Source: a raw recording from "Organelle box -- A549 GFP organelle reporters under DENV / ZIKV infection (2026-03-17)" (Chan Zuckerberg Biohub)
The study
Live A549 human lung adenocarcinoma cells, each well carrying one GFP-tagged organelle marker, were imaged in 3D every 6 h on a spinning-disk confocal in two uninfected wells, a Dengue-virus well and a Zika-virus well. With this marker the listed conditions are uninfected (wells A4, B4) and Dengue (well C4).

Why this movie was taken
It is one uninfected control field, well B4, from a collection made to compare organelle reporters with and without virus; it was not chosen for what it shows. Left: GFP-tagged SLC3A2, a plasma membrane marker, as a maximum projection that may not span the cells' whole depth; gamma 0.7, fixed contrast, brightest parts can saturate. Right: label-free phase reconstructed from brightfield, one plane. 0.353 µm per pixel. Five frames, at 0, 6, 12, 18 and 24 h after the first; filming began a few hours after virus was added to the infected wells. Cells can move, divide or detach unseen between frames. No correction for bleaching, drift or focus. No channel reports infection. Fields of one well may overlap and are not independent replicates.

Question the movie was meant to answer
Without virus, what do cell number, shape, arrangement and the SLC3A2 signal do over 24 h, if anything, as a baseline for the Dengue fields?

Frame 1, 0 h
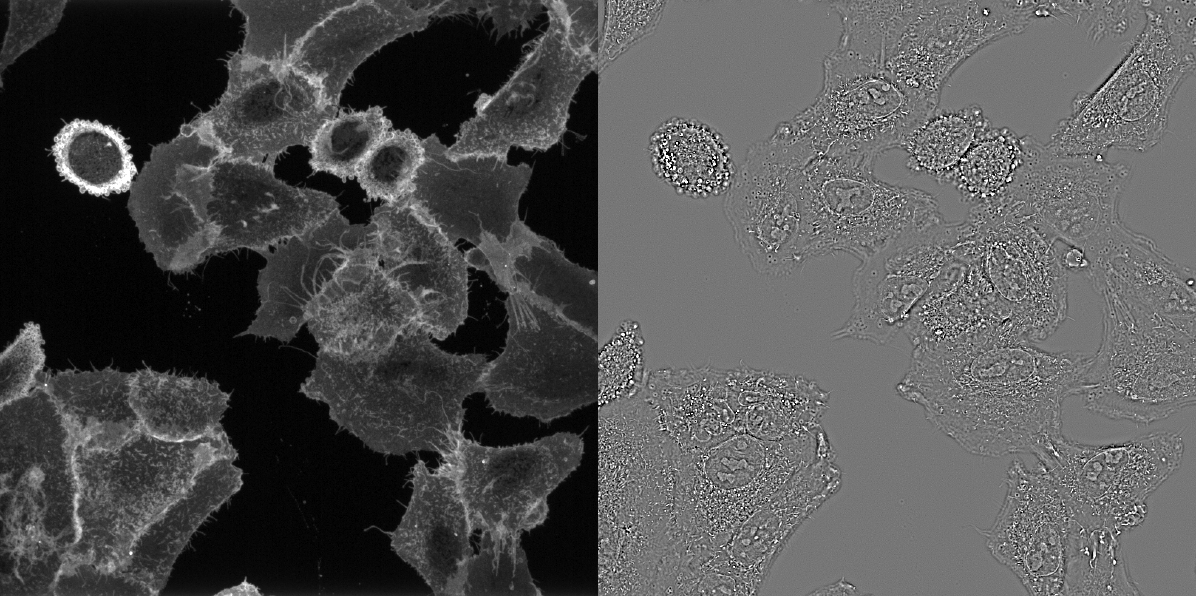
These A549 cells carry GFP on SLC3A2 (CD98hc), a single-pass glycoprotein. In other work it brings amino acid exchangers such as LAT1 to the cell surface and binds integrin β subunits, linking nutrient uptake to adhesion (PMC10562705). Here the tag mainly outlines the plasma membrane. With no virus, the film asks how much division, movement and loss these cells show anyway, against which Dengue fields can be judged.

The cells are subconfluent, covering about 60% of the field, and mostly well spread in loose islands with bare substrate to move or grow into. Nuclei with nucleoli are visible in phase in many of them. SLC3A2 marks the thin sheets faintly and is stronger along contacts, where membranes of neighbours meet or overlap, and in the fine surface projections and filopodia-like spikes at free edges.

Three cells have rounded up, and all three are covered in small ring-shaped blebs, as is a compact cell cut off by the left edge. Two lie pressed together and are probably recent daughters not yet respread, a stage when blebbing is common. The third stands alone; it could be entering or leaving division, poorly attached or dying, and no chromosome marker decides. Rounding stacks folded, steep membrane into the projection, which brightens any rim. Yet the pair, just as compact, has rims only about half as intense, so the lone cell may also carry more reporter. The dim centres may reflect a projection that misses the cells' tops.

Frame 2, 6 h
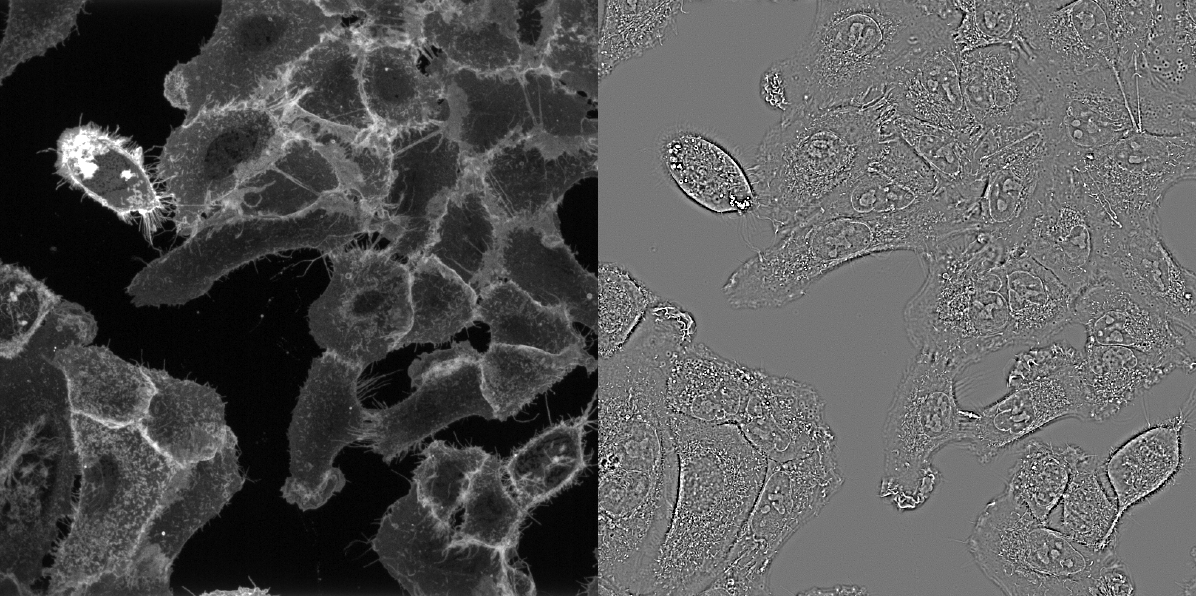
Over these 6 h the cells rearranged strongly, so even uninfected A549 islands are mobile, and cover rose from about 60 to 75% of the field. Spread cells now fill most of the upper gaps, probably through migration, including from outside the field, plus division; the interval is too long to separate these. An elongated cell extends into the open substrate, another has a ruffled tip, and dotted SLC3A2 trails on bare ground are probably membrane left by retraction fibres. SLC3A2 again concentrates along the new contacts and overlaps, while flat sheets look about as bright as before.

The rounded pair is gone and only flat cells occupy its place, which fits daughters respreading, though detachment or displacement cannot be excluded. At the lone cell's site, a single oval cell, probably the same one, has lost its ring blebs and extends spikes toward its neighbour. That makes completed death less likely, but it remains compact and refractile. Its saturated patches could be folded membrane or internal accumulations. Two other cells are compact at this time: the one at the left edge, now smooth rather than blebbed, and a refractile, tapered cell among the lower-right group. So blebbing has subsided, but compact shapes keep arising without virus.

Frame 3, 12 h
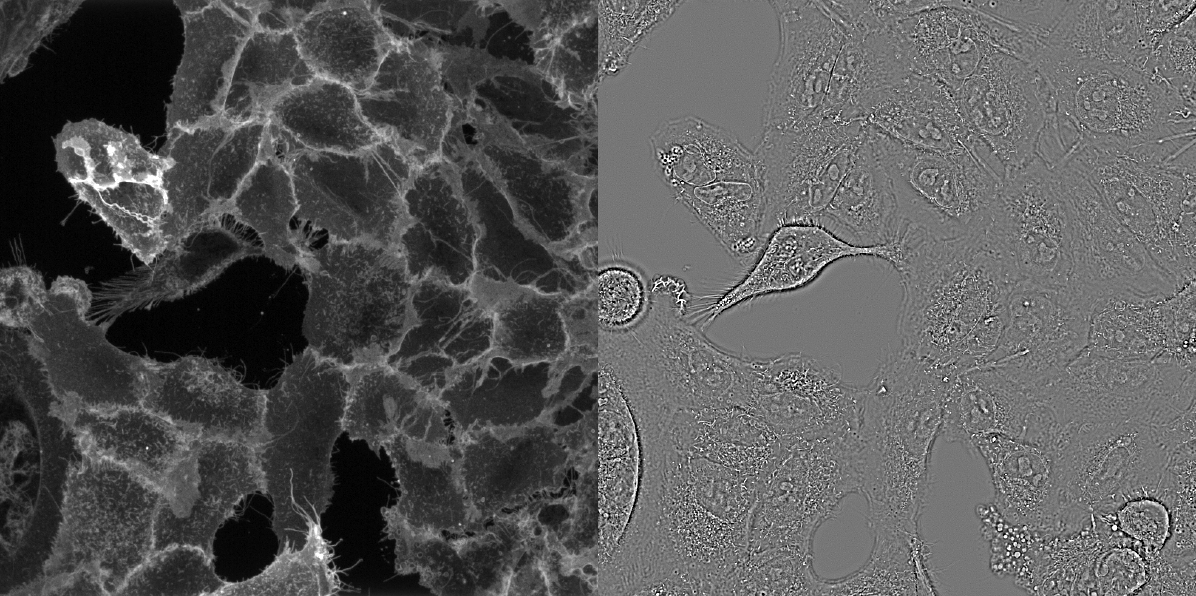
The uninfected cells have joined their separate islands into a nearly continuous sheet covering about 85% of the field, leaving a few pockets of bare substrate. Spreading, migration and probably division all contribute, but 6 h gaps prevent tracing most cells. SLC3A2 marks the new junctions and the broad overlaps where one cell's lamella lies over another, while single-layer sheets stay about as faint as before.

The bright oval cell's site now holds a flattened patch with two nuclei in phase, and an intense, wavy SLC3A2 seam runs between them. Division followed by respreading fits best, with the seam as the border of two sisters, though the division was not seen and a folded binucleate cell is possible. A second, beaded line crosses the lower half. Because this patch, even where flat, stays brighter than its neighbours, rounding alone no longer explains its signal; higher reporter expression is likely.

Beside the remaining gap, a spindle-shaped cell, probably the elongated cell seen before, has contracted, anchored by many retraction fibres. The compact cell at the left edge has become fully round beside a ruffled margin, and rounded cells at the lower right lie near vesicle-rich material; mitosis and death both remain possible, so rounding occurs here without virus.

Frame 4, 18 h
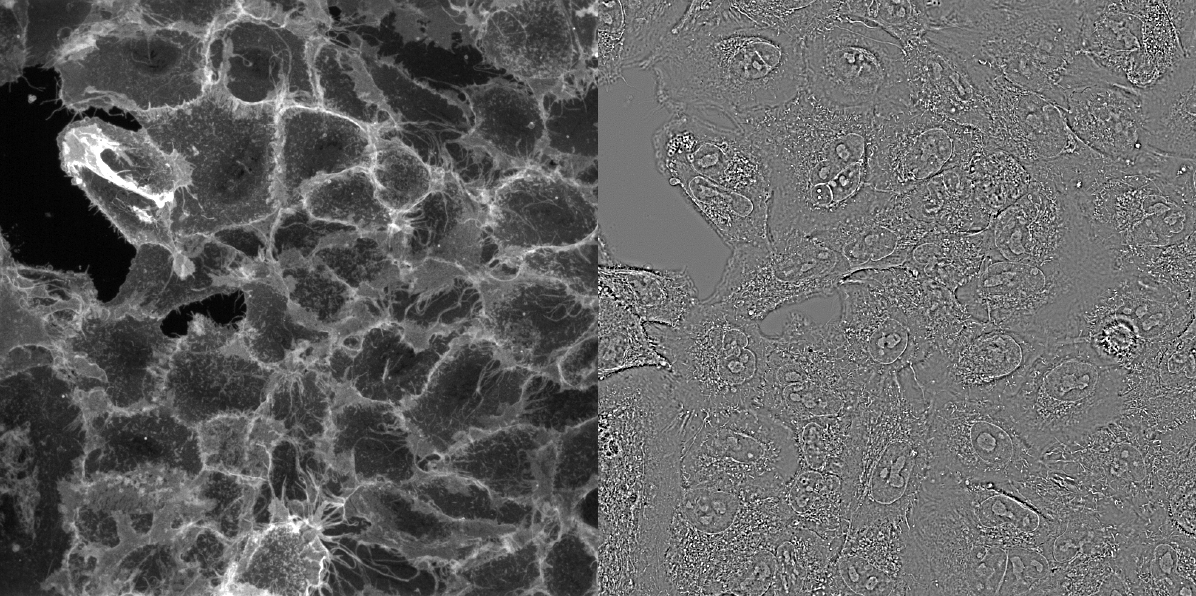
The uninfected sheet keeps closing, to about 95% cover, and is now becoming crowded. Cells have covered both lower pockets and much of the upper-left opening, and only a sliver of the central gap remains. Many outlines look smaller and more tightly packed, which fits division plus inward movement, although no division is caught. With little free substrate left, neighbours push over one another: SLC3A2 shows more broad overlaps and long, fine projections lying across adjacent cells, especially from the bright spiky cell at the bottom. The strongly labelled network more than doubles its share of the covered area, while the faintest, single-layer regions brighten by only about a quarter. Added contact and overlap therefore probably drive most of the rise, but light from overlying membrane or more SLC3A2 per cell could add to it.

The spindle cell's site now holds a flat, nucleated cell without retraction fibres, so its contraction was probably temporary. At the left edge, angular nucleated cells occupy the round cell's place, which fits respreading, perhaps after division. The lower-right rounded cells and the vesicle-rich material are gone, their fates untraced; a compact, refractile body has appeared on the right side. The bright patch still holds two nuclei, and its seam between them has become a broad, saturated band, probably folded or overlapping membrane where two sister cells, or two lobes of one binucleate cell, meet.

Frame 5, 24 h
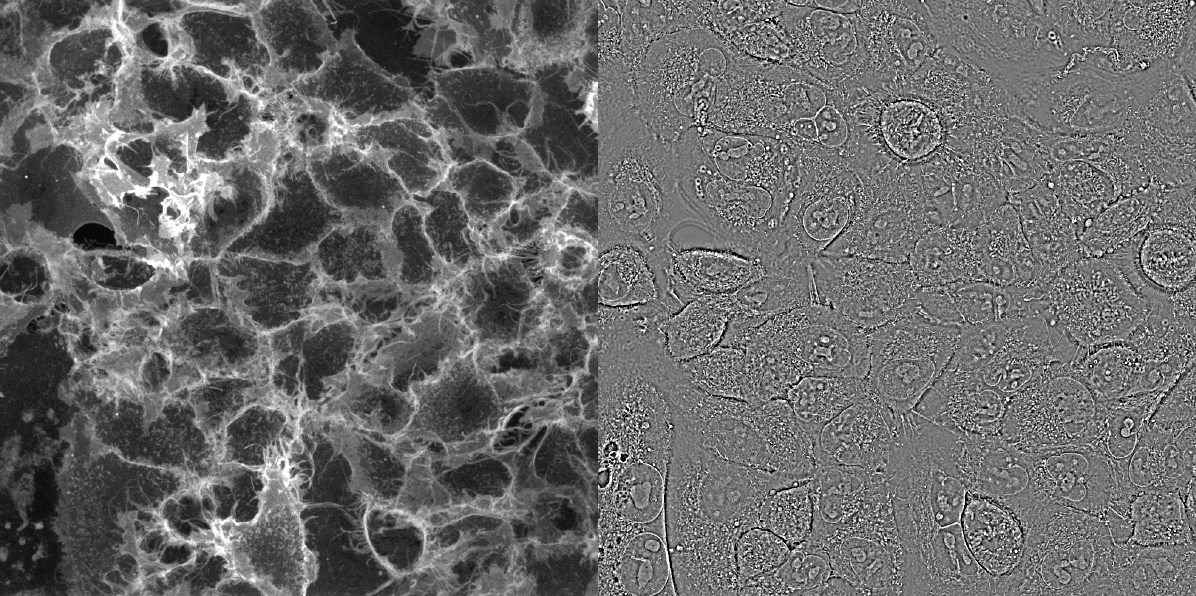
The uninfected cells have now almost completed the sheet. The central gap is sealed, and a thin, faintly labelled cell covers most of the left opening, leaving one small round hole. The hole's smooth, concave edge suggests a membrane margin under tension, though this is a guess. Phase shows cells in the very dim lower-left area, including two large round nuclei about 22 µm across beside a sharply refractile boundary, so darkness there is not bare substrate. This region was near average at 0 h and has dimmed to roughly half since, so constant low expression does not explain it well; a thicker cell whose upper membrane escapes the projection, or a change of cell, are alternatives.

The bright patch still lies over two nuclei, but its saturated band has opened into jagged, overlapping lamellae reaching across neighbours. SLC3A2-rich membrane was therefore redistributed; total signal cannot be judged through saturation. Elsewhere the network of overlaps is denser, while the faintest single sheets change little.

Several compact, rounded cells stand out in phase, one fringed with fine spikes. Mitotic rounding or crowding could explain them; no division is resolved. As a baseline, crowding, overlap, rounding and uneven SLC3A2 signal all arise without virus, so none alone indicates Dengue.

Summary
SLC3A2 pairs with amino acid exchangers and binds integrins in other work; here its GFP tag outlines the plasma membrane and shows uninfected A549 cells building a sheet. At 0 h, spread cells form loose islands covering about 60% of the field, with three rounded, blebbed cells and a blebbed one at the edge. By 6 h cells have filled the upper gaps by migration, division or both. The bright lone cell is oval at 6 h and probably became the flat patch that at 12 h holds two nuclei with a wavy seam between them. Islands merge by 12 h (about 85% cover), while a spindle cell contracts beside the gap; by 18 h a flat cell occupies its site. At 24 h the sheet is almost closed, with one small hole and several compact cells. As space ran out, cells packed tighter and overlapped more, so SLC3A2 grew denser along contacts and projections, mainly after 12 h, while the faintest single layers brightened only by about a quarter. No division or death was resolved.

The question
The movie answers partly. Without virus, cells per field rise from roughly 25–30 at 0 h to 60–70 at 24 h (nuclei and outlines by eye), the islands become a crowded sheet, and outlines generally shrink and tighten. A549 cells double in about 24 h in other work (PMC7781920), so division alone could supply most of this rise, with net inward movement for the rest; the movie cannot separate them. Compact or rounded cells appear at every time, blebs at 0 h and vesicle-rich material at 12 h. Total SLC3A2 signal in the field rises about 2.4-fold, roughly in step with cell number, so the average per cell shows no clear change. Counting error, haze and saturation would hide a modest one, and single cells were not segmented. Other uninfected fields, in this well and in well A4, close and brighten similarly, but a few fields cannot give the well-to-well spread needed for judging Dengue.

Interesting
1. One site keeps the brightest SLC3A2 while its membrane goes from a rounded rim (0 h) to a seam between two nuclei (12 h), a band (18 h) and spreading lamellae (24 h). A high-expressing lineage is likely, since the equally rounded pair at 0 h is about half as intense; one division fits, but a binucleate cell is open. Frequent imaging with a chromatin marker, unsaturated exposure and antibody against endogenous SLC3A2 would test this.

2. Cells overlap broadly as space closes (18 and 24 h). Contact inhibition of locomotion may be weak, with lamellae crawling over neighbours. Overlap is fairly clear; its cause is a guess. Mixing cells with two membrane colours and viewing z-sections would show who lies over whom.

3. The lower-left edge dims to roughly half between 0 and 24 h while the rest brightens, and holds large profiles, sharply bounded in phase at 12 and 24 h, with two large nuclei at 24 h. It could be a thick, enlarged or multinucleate cell, or a low-expressing one that moved in; confidence is low because the edge cuts it off. DNA staining, z-sections and a second membrane dye would tell.

